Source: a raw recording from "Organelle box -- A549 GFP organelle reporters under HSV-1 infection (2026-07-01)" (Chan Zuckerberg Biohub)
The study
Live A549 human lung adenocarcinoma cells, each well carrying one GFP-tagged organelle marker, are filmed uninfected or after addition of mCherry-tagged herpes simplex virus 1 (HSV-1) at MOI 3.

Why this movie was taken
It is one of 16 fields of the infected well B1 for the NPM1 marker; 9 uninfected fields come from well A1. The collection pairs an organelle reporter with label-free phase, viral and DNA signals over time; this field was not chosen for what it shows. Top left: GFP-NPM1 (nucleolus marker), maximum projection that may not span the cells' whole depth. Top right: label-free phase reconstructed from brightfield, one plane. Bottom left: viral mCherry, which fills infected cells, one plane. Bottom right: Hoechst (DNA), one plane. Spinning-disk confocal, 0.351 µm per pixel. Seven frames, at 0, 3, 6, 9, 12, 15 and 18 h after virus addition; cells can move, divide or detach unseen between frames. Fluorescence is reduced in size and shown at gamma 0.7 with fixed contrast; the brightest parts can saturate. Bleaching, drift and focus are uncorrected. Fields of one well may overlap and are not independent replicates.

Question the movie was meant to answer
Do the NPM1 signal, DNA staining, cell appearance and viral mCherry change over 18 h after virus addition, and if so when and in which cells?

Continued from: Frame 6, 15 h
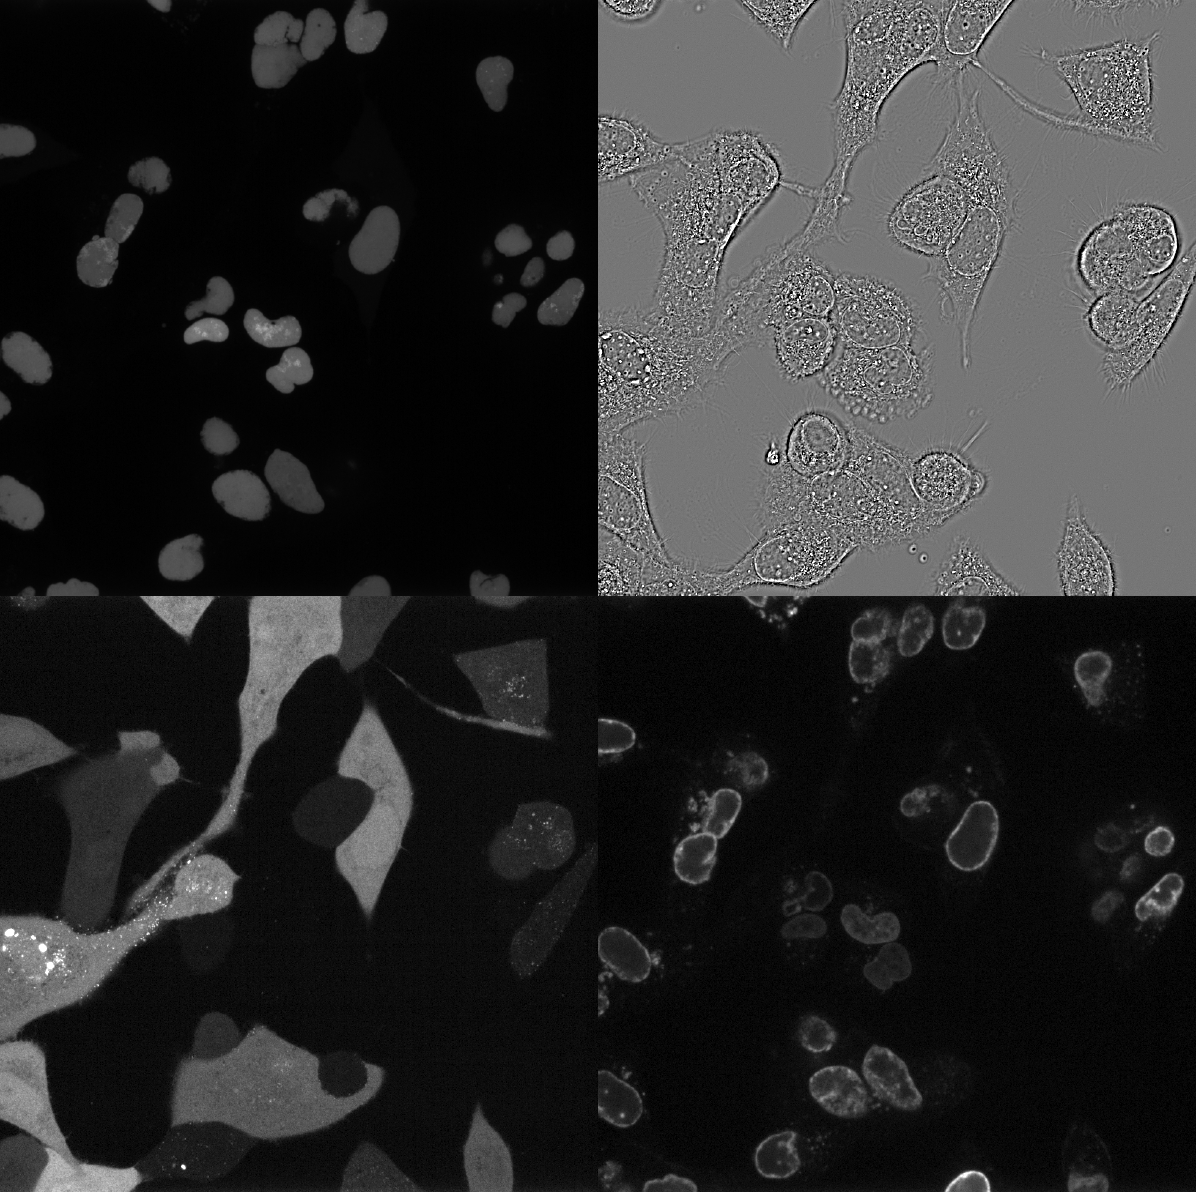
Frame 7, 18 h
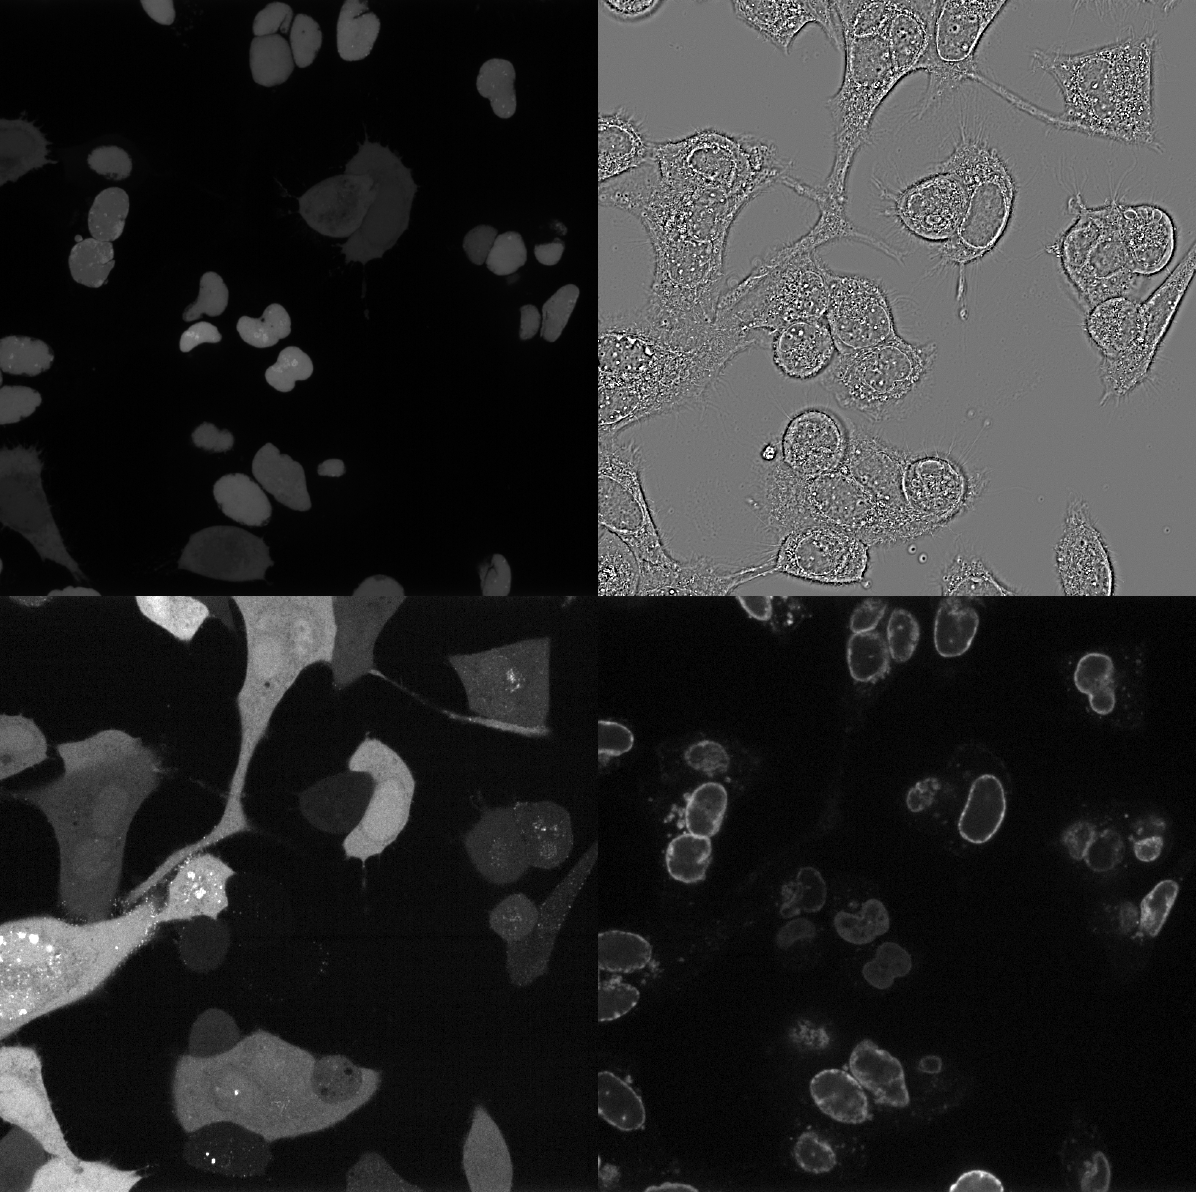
Late in infection, some cells lose the ability to hold NPM1 in the nucleus at all. In both members of the contacting pair, the positive cell at the left edge, a brightly positive process-bearing cell near the lower left corner and a cell at the sheet's lower edge, GFP fills the whole cell dimly. In the pair, cytoplasm and nucleus are now about equally bright, whereas at 15 h the cytoplasm held only a few per cent of the nuclear level. The pair's summed GFP falls only by about a fifth, so the nuclear pool has mostly spread into a larger volume. This supports the leak suspected at 15 h. mCherry bleed-through is unlikely, since the puncta-rich cell is bright in mCherry without comparable GFP haze.

The mCherry-bright member of the pair keeps an intact Hoechst rim, so its nucleus has not collapsed. Its envelope or pores have probably become permeable; HSV-1 dilates nuclear pores in Vero cells by 16 h (PMC6584977). Altered transport or cleavage freeing GFP could do the same. Occasional uninfected cells also show whole-cell GFP, including a mitotic one, but a spread example kept a nucleus about three times brighter, with nucleoli. Two leaking cells have only weak mCherry, so leakage does not simply track reporter level.

That cell has contracted to a crescent, leaving a thin retraction fibre. A rounded cell on the large spread cell has gained mCherry. The central cluster retains nuclear NPM1 but is mixed: its spiky member is strongly positive with a faint chromatin rim, one neighbour is weakly positive, and two remain near background without clear rims, so only their infection is uncertain.

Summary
HSV-1 replicates in the nucleus, where its growing compartments compete with chromatin and nucleoli for space and machinery. GFP-NPM1 reports nucleolar organisation because it concentrates where rRNA production sustains the granular layer. At 0 h most nuclei held bright, lobed nucleoli, with some variation. By 3 h most had lost NPM1 contrast before any mCherry was detectable; by 6 h many cells had narrowed or rounded, one isolated cell was positive and the first chromatin rims appeared. By 9 h viral expression was widespread but uneven, and several positive nuclei had Hoechst rims around dark interiors, probably chromatin displaced by replication compartments. Between 12 and 15 h mCherry strengthened, rims spread and nearly all nucleoli lost their contrast, including those of weak or negative cells, and some neighbouring positive cells probably fused. At 18 h several cells showed GFP throughout the cytoplasm, probably because NPM1 or a GFP fragment had escaped the nucleus. Nucleolar loss often preceded chromatin displacement, although one spindle cell kept displaced NPM1 patches for a time.

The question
Yes, all four change, at different times in different cells. Median nucleolus-to-nucleoplasm NPM1 contrast falls from 4.3 at 0 h to 3.0 at 3 h, 2.3 at 6 h, 1.8 at 9 h, 1.5 at 12 h, 1.3 at 15 h and 1.2 at 18 h; two other infected fields follow a similar course. Cell retraction is plain at 6 h: cells cover 77% of the field at first and 59% by 9 h, though some later re-spread. mCherry is convincing at 6 h in one cell, widespread at 9 h and brighter through 18 h. Hoechst rims start in one or two nuclei at 6 h, are clear from 9 h in positive cells and common by 15 h. In two uninfected fields mCherry never appears, NPM1 contrast stays above 4, no comparable progression of chromatin rims is seen and cells spread to cover about 95%, so the changes belong to the infected well rather than to dye, light or time. Cause within single cells is less certain: three-hour gaps break tracking, and NPM1 also disperses where mCherry is absent. Mean nuclear GFP falls by over half, against about 13% in uninfected fields, so bleaching explains little of it; the projection exaggerates loss when compact nucleoli disperse, and reduced synthesis or leakage may add.

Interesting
First, whole-cell GFP at 18 h does not follow mCherry level: two leaking cells are weakly positive, while the puncta-rich cell shows no comparable haze. Nuclear permeability, altered transport or NPM1 cleavage could explain it. I am confident of the redistribution, not its mechanism; a nuclear-import reporter, lamin imaging and a blot for free GFP would separate these.

Second, NPM1 leaves nucleoli hours before the reporter is visible, and central neighbours kept nucleoli until 12 h, then lost most contrast without clear rims or strong mCherry. Uninfected fields rule out dye and light as sufficient causes. Early viral proteins are likely, since UL24 alone can relocate nucleophosmin (PMC3019417); abortive infection or signals from neighbouring cells remain possible. Staining for ICP4, ICP8 and UL24, with UV-inactivated virus, would test it.

Third, cells probably fuse. Two adjoining cells outlined separately at 6 h share one mCherry-filled body with two nuclei at 9 h, and the spindle cell, its broad neighbour and a rounded cell, unequal in mCherry at 12 h, form one continuous, similarly bright body at 15 h. These cells were separate earlier, so pre-existing multinucleation is unlikely there; overlap remains possible. Mixing differently labelled cells and imaging faster would decide.

